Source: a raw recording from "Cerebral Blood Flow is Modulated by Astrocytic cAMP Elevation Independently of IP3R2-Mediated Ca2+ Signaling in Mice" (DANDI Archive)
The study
The authors ask whether raising cAMP in mouse cortical astrocytes changes blood vessel diameter, and whether this needs calcium release through the IP3 receptor type 2. bPAC, a bacterial enzyme that makes cAMP under blue light, was expressed in astrocytes by AAV. Other recordings include control mice, IP3R2 knockouts, startle and whisker stimulation.

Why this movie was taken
It is one of many recordings of astrocyte cAMP around a blue-light pulse, with different pulse lengths and control mice for comparison. A female C57BL/6j bPAC mouse, 11 weeks, under ketamine-xylazine, received a 1 s pulse. Somatosensory cortex is seen from above with a one-photon macroscope. Left: fluorescence of Pink Flamindo in astrocytes, which brightens as cAMP rises; vessels are dark and single cells are not resolved. Right: smoothed brightness change from the first 18 s (mid-grey none, white brighter, black dimmer; range ±22.7%). Blood volume, movement and bleaching also alter brightness; motion and bleaching are not corrected. The clip is an excerpt, 0 to 119.2 s, 150 frames 0.8 s apart, each averaging 4 raw frames. Blue light is on from 18.9 to 19.9 s; the even flash then is light leaking into the camera. Scale not recorded; the view may be rotated or mirrored.

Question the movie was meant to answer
Does the astrocyte cAMP signal change around the blue-light pulse and, if so, when, where and for how long?

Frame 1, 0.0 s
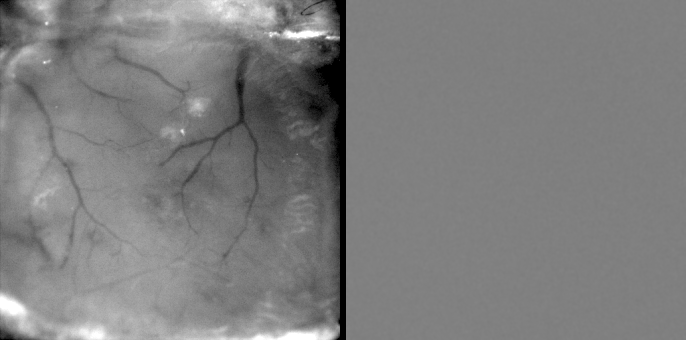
The cortex under this window is a sheet of astrocytes wrapped around a branching vascular tree, and the astrocytes carry two added proteins: bPAC, which makes cAMP from ATP under blue light, and Pink Flamindo, which brightens when it binds cAMP. Normally astrocytes make cAMP through their own adenylyl cyclases, driven by Gs-coupled receptors such as those for noradrenaline or adenosine, and phosphodiesterases break it down. Their endfeet sheathe penetrating vessels and capillaries, so astrocyte cAMP could plausibly influence vessel tone. The light pulse bypasses the receptors; the size and duration of any rise should then reflect bPAC's activity, which in other work outlasts the light by seconds to tens of seconds, set against cAMP breakdown.

The astrocytes are now at rest, before any stimulation and under an anaesthetic that includes xylazine, which dampens noradrenaline release. Pink Flamindo gives a diffuse glow pooled from many cells, while surface vessels stand out dark because blood absorbs light and lacks the sensor. The brighter patches could be dense expression or autofluorescent tissue, so raw brightness is not a map of cAMP level. The change map is almost uniformly neutral, so no region departs appreciably from the pre-pulse average, which includes this moment.

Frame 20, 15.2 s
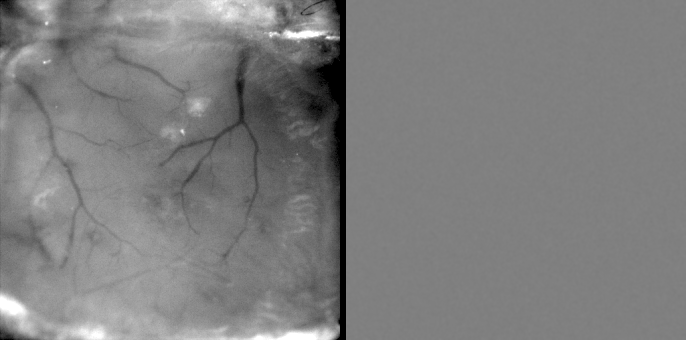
The astrocytes hold a steady resting state through the first 15 s: Pink Flamindo brightness stays at the pre-pulse average everywhere on the change map, with no wave, patch or vessel-following pattern. The simplest reading is that cAMP production and phosphodiesterase breakdown are balanced across the population. Rises confined to a few cells or endfeet would be lost in this pooled signal.

The steadiness also suggests that the light used to excite the sensor is not progressively driving bPAC, since accumulating cAMP should have appeared as a slow brightening, unless bleaching happened to cancel it. A constant low dark activity of bPAC would not show, because the map reports only change. The surface vessels keep their course and apparent width, so there is no visible sign of a large spontaneous blood-volume swing. This gives a quiet baseline against which to judge the pulse, still about 4 s away.

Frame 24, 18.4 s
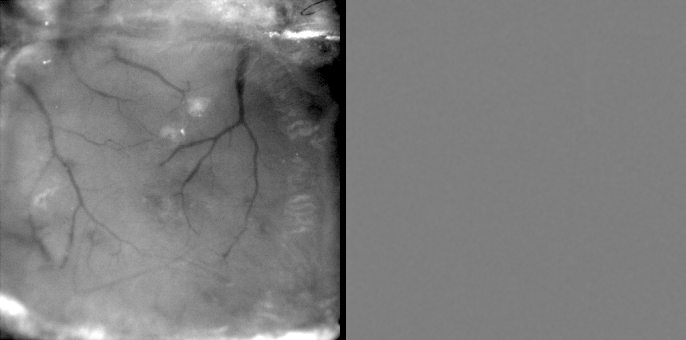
The astrocytes are still at rest in the last frame before the blue light: Pink Flamindo stays at its pre-pulse average across the cortex, with no patch, wave or vessel-following change, and the surface vessels keep their course and apparent width. Production and breakdown of cAMP therefore still look balanced at the scale of the whole population, and nothing has begun to rise or fall ahead of the stimulus.

That matters for timing. Any sustained departure after 19.9 s can be set against a level baseline rather than a drift already under way. The baseline alone cannot say whether such a change would come from cAMP, since blood volume or tissue movement set off by the light could also alter brightness. Brightening during the pulse itself will be uninformative, because leaked blue light will mask the sensor.

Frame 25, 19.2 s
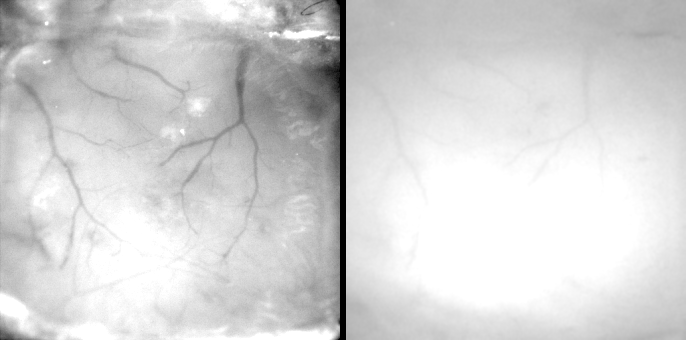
The astrocytes are now under the blue light, the moment when bPAC should be switching on: its flavin-binding BLUF domain absorbs blue photons and relieves the attached cyclase, which then converts ATP to cAMP. The frame cannot isolate that step, because the whole cortex brightens within one 0.8 s frame and light leaking into the camera adds to whatever Pink Flamindo is already reporting.

The brightening is not even across the tissue. It saturates the change map over a broad central and lower region and weakens toward the margins, so cells there probably receive the largest dose, although leak and an early sensor rise cannot be told apart here. Surface vessels brighten proportionally less, probably because haemoglobin absorbs blue light strongly; this is not evidence of dilation or of a perivascular cAMP pattern.

Once the light is off, a bPAC-driven rise should outlast the pulse and may still be building. Some mApple-based sensors brighten artificially under blue light (PMC13167472), but Pink Flamindo without bPAC showed little increase in cultured cells (PMC5544736), so an immediate brief offset is a smaller worry than a masked onset.

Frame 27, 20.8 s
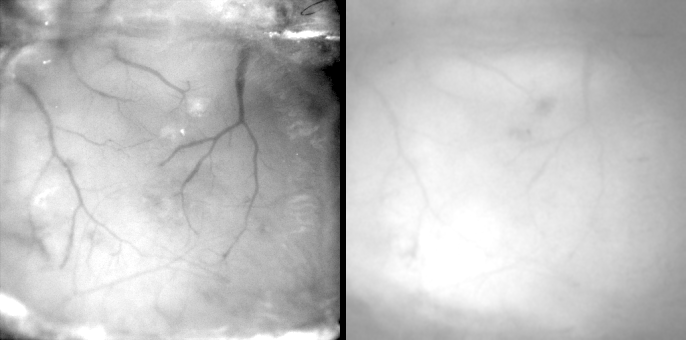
The astrocyte layer stays well above its pre-pulse brightness after the blue light has ended, by about 8% at the upper right and up to 23% in the lower-left cortex. Leaked light no longer explains this: in a control mouse from the same study given a longer, 3 s pulse, brightness was within about 2 percentage points of baseline almost at once after the light and within 0.3 points about 2 s later. The rise spans most of the exposed cortex and fades toward its edges, a patchiness that probably combines light dose with bPAC and sensor expression. Vessels change proportionally less, as expected where blood covers sensor-bearing tissue. So do two patches that were bright at rest; their absolute gain is only slightly smaller than their neighbours', so added brightness that does not respond to cAMP, such as autofluorescence, is the simplest reason.

The bright zone shrinks between 20.0 and 20.8 s, but this is mainly the end of leaked light, which still contributes to the 20.0 s frame. It is not evidence that cAMP is already falling. bPAC should keep making cAMP for seconds after the light, because its lit state outlasts the pulse.

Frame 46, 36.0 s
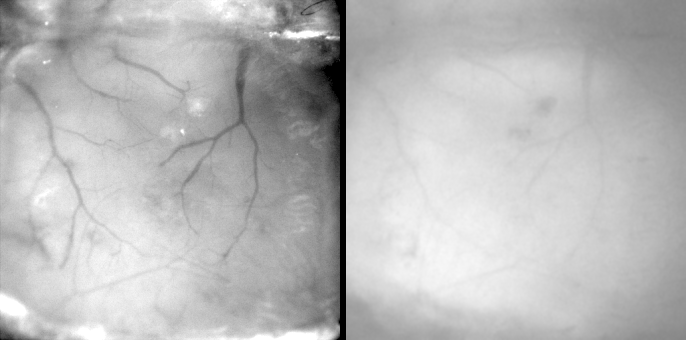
The astrocytes have passed through a broad maximum and are only beginning to recover 16 s after the blue light. Pink Flamindo went on climbing in the upper cortex after the pulse, gaining about 1.5 percentage points to peak near 24.8 s, while the lower cortex was already on its plateau at about 21.6 s. By 36.0 s both have lost only around 15% of their peak. The shrinking near-ceiling core in the lower left reflects the map's display limit more than a fast local fall: its signal declines slowly, from about 23% to 20%, much as elsewhere. Nothing spreads outward as a wave between astrocytes.

A rise that continues for some 5 s fits bPAC's lit state outlasting the light, together with cAMP binding to the sensor, which takes up to 5 s in vitro (PMC5544736). The earlier plateau in the strongly lit cortex suggests that cAMP, or the sensor, was already near its ceiling there. A direct light effect on the fluorophore should not build up after the light. The slow early decline fits waning synthesis against phosphodiesterase breakdown, possibly flattened by sensor saturation. Surface vessels show no obvious width change, but capillary blood-volume increases could still contribute to the dimming.

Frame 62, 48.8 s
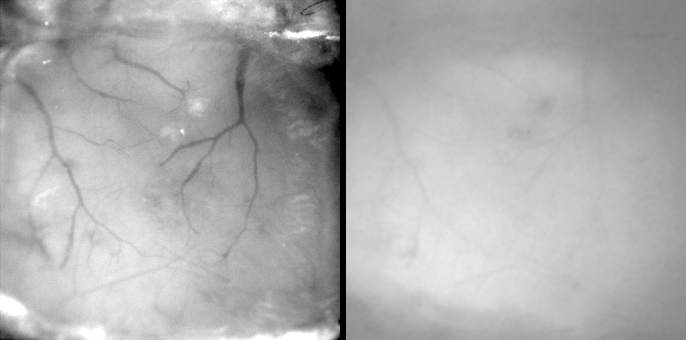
The astrocytes are returning toward rest, but Pink Flamindo remains well above its pre-pulse level across most of the exposed cortex 29 s after the blue light ended. The decline has quickened since the plateau and it is not parallel: between 36.0 and 48.8 s the upper-left cortex loses about a third of its remaining rise, from 12% to 8%, while the lower-left and lower-right cortex lose only about one eighth to one seventh. The lower-left cortex stays highest, at about 17%, and the upper margin is nearest to baseline.

The lower cortex peaked at very different levels on the left and right yet keeps its signal on both sides, so peak brightness alone does not set persistence. If this is cAMP, the lower tissue may hold enough to keep the sensor near saturation, hiding part of the fall, or may clear it more slowly. bPAC in neurons lets its downstream response fall by half in about 10 s (PMC8522238), so phosphodiesterases are probably outpacing production now. No spreading wave appears. Surface vessels show no clear width change; the small shifts in their contrast on the map come and go between frames, probably from movement.

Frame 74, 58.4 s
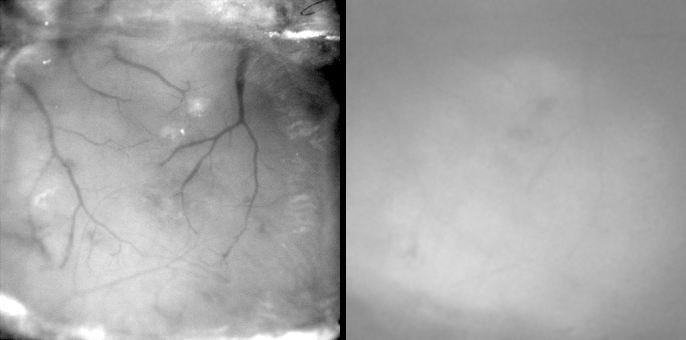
The astrocytes continue to recover, yet Pink Flamindo is still clearly above its pre-pulse level over much of the cortex about 38 s after the blue light. The fall has no rebound or travelling front, and it remains uneven: the upper-left cortex loses more than 40% of its remaining rise in these 10 s and reaches about 5%, while the lower-left cortex, still highest at about 15%, loses only about 15% of its own and the right cortex about as little.

If this is cAMP, bPAC's lit state should be mostly gone by now, judging by its lifetime in other work, so phosphodiesterases probably dominate. The slower lower region may have received more light or expressed more bPAC, and sensor nearing saturation there would hide part of the fall. Regional blood-volume change could also contribute; bleaching is too small, since the control mouse lost only about 0.6% by this time. The vessel imprint on the map weakens, as expected when the surrounding rise shrinks, though it flickers with movement; the vessels themselves show no obvious width change.

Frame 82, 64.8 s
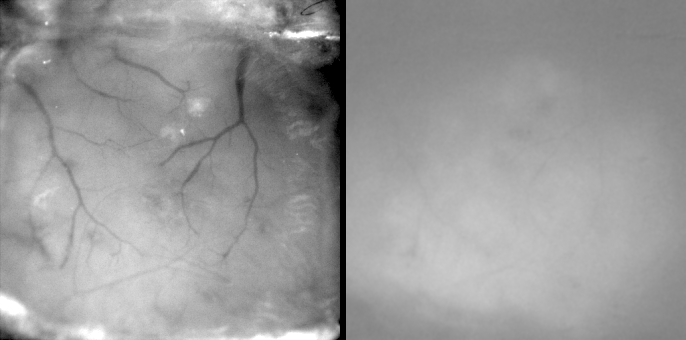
The astrocytes keep returning toward rest, and about 45 s after the blue light the left and lower-left cortex, which had lagged, now loses the most signal. The lower left falls from about 15% to 12% above its pre-pulse level, at roughly 0.45 percentage points per second, twice its pace some 15 s earlier. Much of the central and lower cortex is still well raised, while the upper margins are close to baseline. There is no rebound or moving front.

A fall that speeds up from a high level is not what first-order removal would give with a sensor that follows cAMP in proportion. It fits cAMP dropping out of the range where Pink Flamindo is nearly saturated, or phosphodiesterases freed from their own saturation. Nor is the loss proportional across the cortex: the upper areas lose 35 to 50% of what remains, the lower left about 20% and the lower centre about 15%. Bleaching and a slowly recovering fluorophore are both poor explanations, because the control mouse shows neither a lasting rise nor more than about 1% loss. The surface vessels show no obvious width change, so the dimming has no visible large-vessel counterpart; capillary blood volume cannot be judged here.

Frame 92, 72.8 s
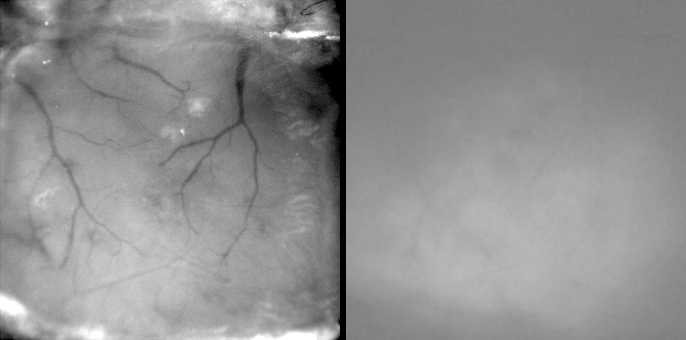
The astrocytes continue their slow return toward rest, and a 1 s pulse has now left Pink Flamindo raised for about 53 s across the central and lower cortex. The signal dims gradually over these 8 s, again most clearly in the left and lower-left cortex, which fall to about 6% and 9%. The upper-central cortex is approaching baseline at about 2% and the upper left is within 1%, so the raised area shrinks downward.

This is not simply weaker areas reaching baseline first: the upper-left cortex peaked higher than the lower right, at about 15% against 13%, yet is almost back while the lower right still holds about 6%. Nor does it look like a travelling front, because each area declines from its own peak in place. If this is cAMP, the lower tissue either made more of it than the sensor could report or clears it more slowly, with little new synthesis from bPAC. The uppermost cortex sits near its pre-pulse level, but a small residual rise there may be offset by bleaching, which took about 0.9% from the control mouse by this time. The surface vessels keep their apparent width.

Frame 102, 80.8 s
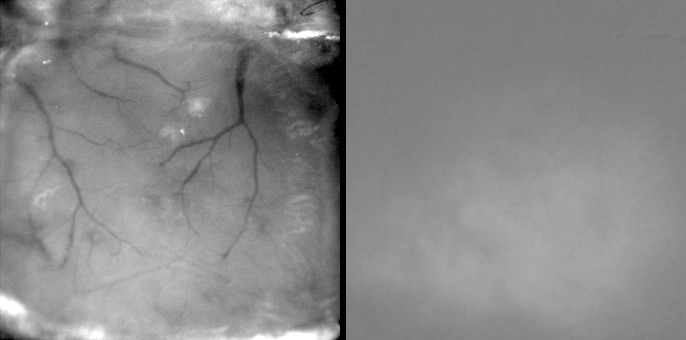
The astrocytes are still returning toward rest about 61 s after the blue light, with Pink Flamindo modestly raised over the central and lower cortex and near its pre-pulse level across the upper cortex. The dimming is smooth, without a rebound or moving front, and is again clearest on the left. The lower-left cortex lost its lead at about 73 to 77 s, leaving the strongest remaining rise, about 6%, in the lower-central to right cortex.

Two explanations fit this change of rank. Astrocytes on the left may clear cAMP faster, through more phosphodiesterase activity or less residual bPAC activity. Or the lower-central and right cells may have made more cAMP than the left from a larger light dose or more bPAC, hidden early on by a lower sensor ceiling; with a saturating sensor, even one shared clearance rate would then reorder the regions. Regional blood volume could tip a small difference. Within the fading area, the patches stay in place, which favours local recovery over cAMP spreading sideways. The surface vessels keep their apparent width.

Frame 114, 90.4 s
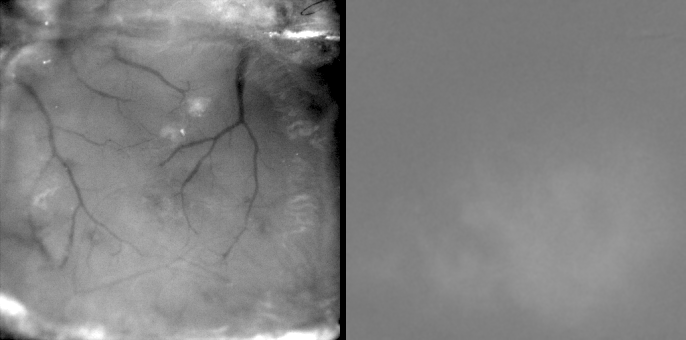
The astrocytes are close to rest over much of the cortex about 70 s after the blue light, with a small Pink Flamindo rise of some 3 to 4% left mainly in the lower-central to right area. The left cortex has reached its pre-pulse level, while the remaining patches dim in place without a rebound or travelling front. If this is cAMP, phosphodiesterases are probably removing the last of the excess, latest in the lower-central and right cortex.

The upper cortex now sits about 1% below its pre-pulse brightness. The control mouse, which had no lasting rise, had drifted down by about 1.2% at the same time, so bleaching or a similar slow drift is enough to explain this. It would make the signal appear to end slightly sooner than cAMP does. A true cAMP undershoot, for example through PKA-stimulated phosphodiesterase, is possible but unsupported by so slight a change. The surface vessels show no obvious width change.

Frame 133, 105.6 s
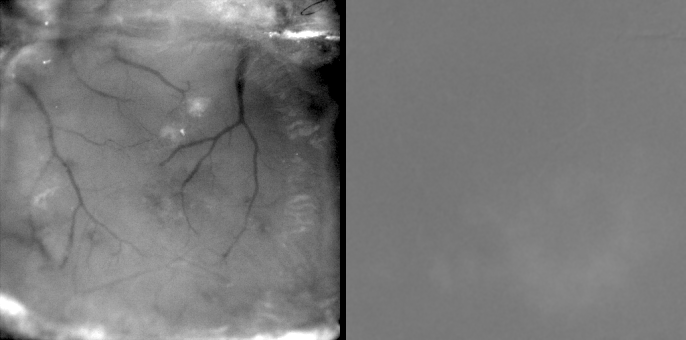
The astrocytes have almost completed their return to rest about 86 s after the blue light, with only a trace of the Pink Flamindo rise left in the lower-central to right cortex. That last patch dims steadily in place, from about 4% at its brightest to 1.5%, and its interior flattens into the surroundings, leaving a faint arc along its lower and right side. No rebound or outward front appears. If this is cAMP, phosphodiesterases are probably clearing the last excess, with local differences in the amount made, clearance or residual synthesis deciding where it lingers.

The upper and left cortex now sits about 1.5 to 2% below its pre-pulse brightness. This shallow deficit is broad, does not follow the earlier response and is close to the drift of about 1.2% in the control mouse, so bleaching is likelier than a cAMP undershoot; a small blood-volume increase could add to it. The same loss could hide a small remaining rise, so the return to baseline gives only an approximate duration. The surface vessels show no obvious width change.

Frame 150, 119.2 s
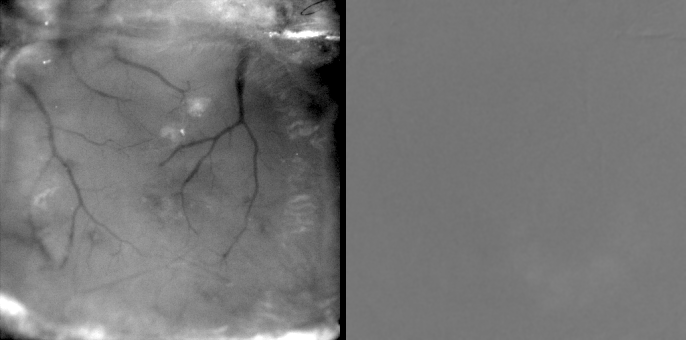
The astrocytes are back at rest nearly everywhere about 99 s after the blue light. The faint arc in the lower-central cortex keeps dimming in place, its right limb fading until only a thin crescent remains. The crescent is now only at about its own pre-pulse brightness, but stands roughly 1.5 percentage points above surroundings that have drifted to about 1.7% below theirs. If that drift is bleaching, as a 1.6% loss in the control mouse by this time suggests, a small cAMP excess probably persists along this strip.

Across the movie, the signal was level before the pulse, reached its maximum about 2 to 5 s after it, held a slowly falling plateau, then declined faster before tailing off. Allowing for drift, the upper cortex was within 1 point of baseline by about 55 to 70 s after the pulse, the left by about 70 to 85 s and the lower-central by about 95 s, without a wave or rebound. That far outlasts 1 s of light and fits bPAC-made cAMP; a fluorophore light response is unlikely to be the main cause, because the control mouse lost its flash within about 2 s. The surface vessels show no obvious width change.

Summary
The astrocytes here carry bPAC, which makes cAMP from ATP under blue light, and Pink Flamindo, which brightens when it binds cAMP; phosphodiesterases break cAMP down. Until 18.4 s Pink Flamindo stayed level, consistent with balanced production and breakdown. During the pulse (19.2 s), leaked light masked the sensor. By 20.8 s the astrocyte layer was 8 to 23% brighter across most of the exposed cortex. The upper cortex went on rising to about 24.8 s, while the lower cortex reached its plateau at about 21.6 s. The signal lost only about 15% of its peak by 36.0 s, then fell faster, first in the upper cortex and later in the lower left. The rise was still broad at 58.4 s, modest and mainly central and lower by 80.8 s, and a faint crescent relative to its surroundings at 119.2 s, with most cortex 1 to 2% below its starting brightness, close to the drift in a control mouse. The response faded in place, without a wave or rebound. Phosphodiesterases probably outpaced synthesis as bPAC's lit state decayed. Surface vessels showed no obvious width change; the best-resolved ones stayed within a few percent.

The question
Yes. The astrocyte signal is level through 18.4 s, raised over most of the exposed cortex by 20.8 s, and maximal about 2 to 5 s after the pulse. Allowing for drift, it comes within 1 percentage point of baseline after about 55 to 70 s in the upper cortex, 70 to 85 s on the left and about 95 s in the lower-central cortex, where a trace remains at 119.2 s. The onset itself is hidden by leaked light at 19.2 s. This movie alone cannot prove that the change is cAMP, but a control mouse given a longer, 3 s pulse returned to within 0.3 points of baseline about 2 s after the light and then only drifted down 1.6%. A direct light effect on the sensor is therefore unlikely to be the main cause. Only one control recording was compared, and its sensor expression may differ. Regional capillary blood volume is not measured.

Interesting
1. Recovery differs by region, and peak size does not predict it. The upper-left cortex peaked higher than the lower right (about 15% against 13%) but was back some 30 s or more sooner, and the lower left lost its lead at about 73 to 77 s. A second 1 s recording from this mouse repeats the pattern. Larger light dose or more bPAC in the lower-central and right cortex, with a saturated sensor hiding the extra cAMP, could explain it as well as slower clearance. Confidence is high for the pattern, low for the cause. Test: map the blue-light dose, vary it, fit regional decays, and add phosphodiesterase inhibition and expression histology.

2. The signal holds a plateau and then falls faster, as expected when a nearly saturated readout comes back into range; a saturating curve fits every region better than a simple exponential. In the same mouse a 200 ms pulse gave nearly the same peak in the lower cortex (about 20 to 22%) but half-recovery in 20 to 31 s across regions instead of 32 to 51 s. So above a certain dose, duration reports the pulse better than height does. The rise after the 200 ms pulse also built for several seconds, as an enzyme active after the light would produce. Confidence is moderate; phosphodiesterase saturation could contribute. Test: graded pulses and a lower-affinity sensor.

3. Two patches bright at rest respond proportionally less (58.4 s). At 20.8 s their absolute gain was about 86 and 93% of their surroundings', so extra brightness that does not respond to cAMP, probably autofluorescence, explains most of it, with less need for local loss of bPAC or sensor saturation. Confidence is fairly high for the weak response, moderate for its cause. Test: two-photon imaging, spectral checks and histology.

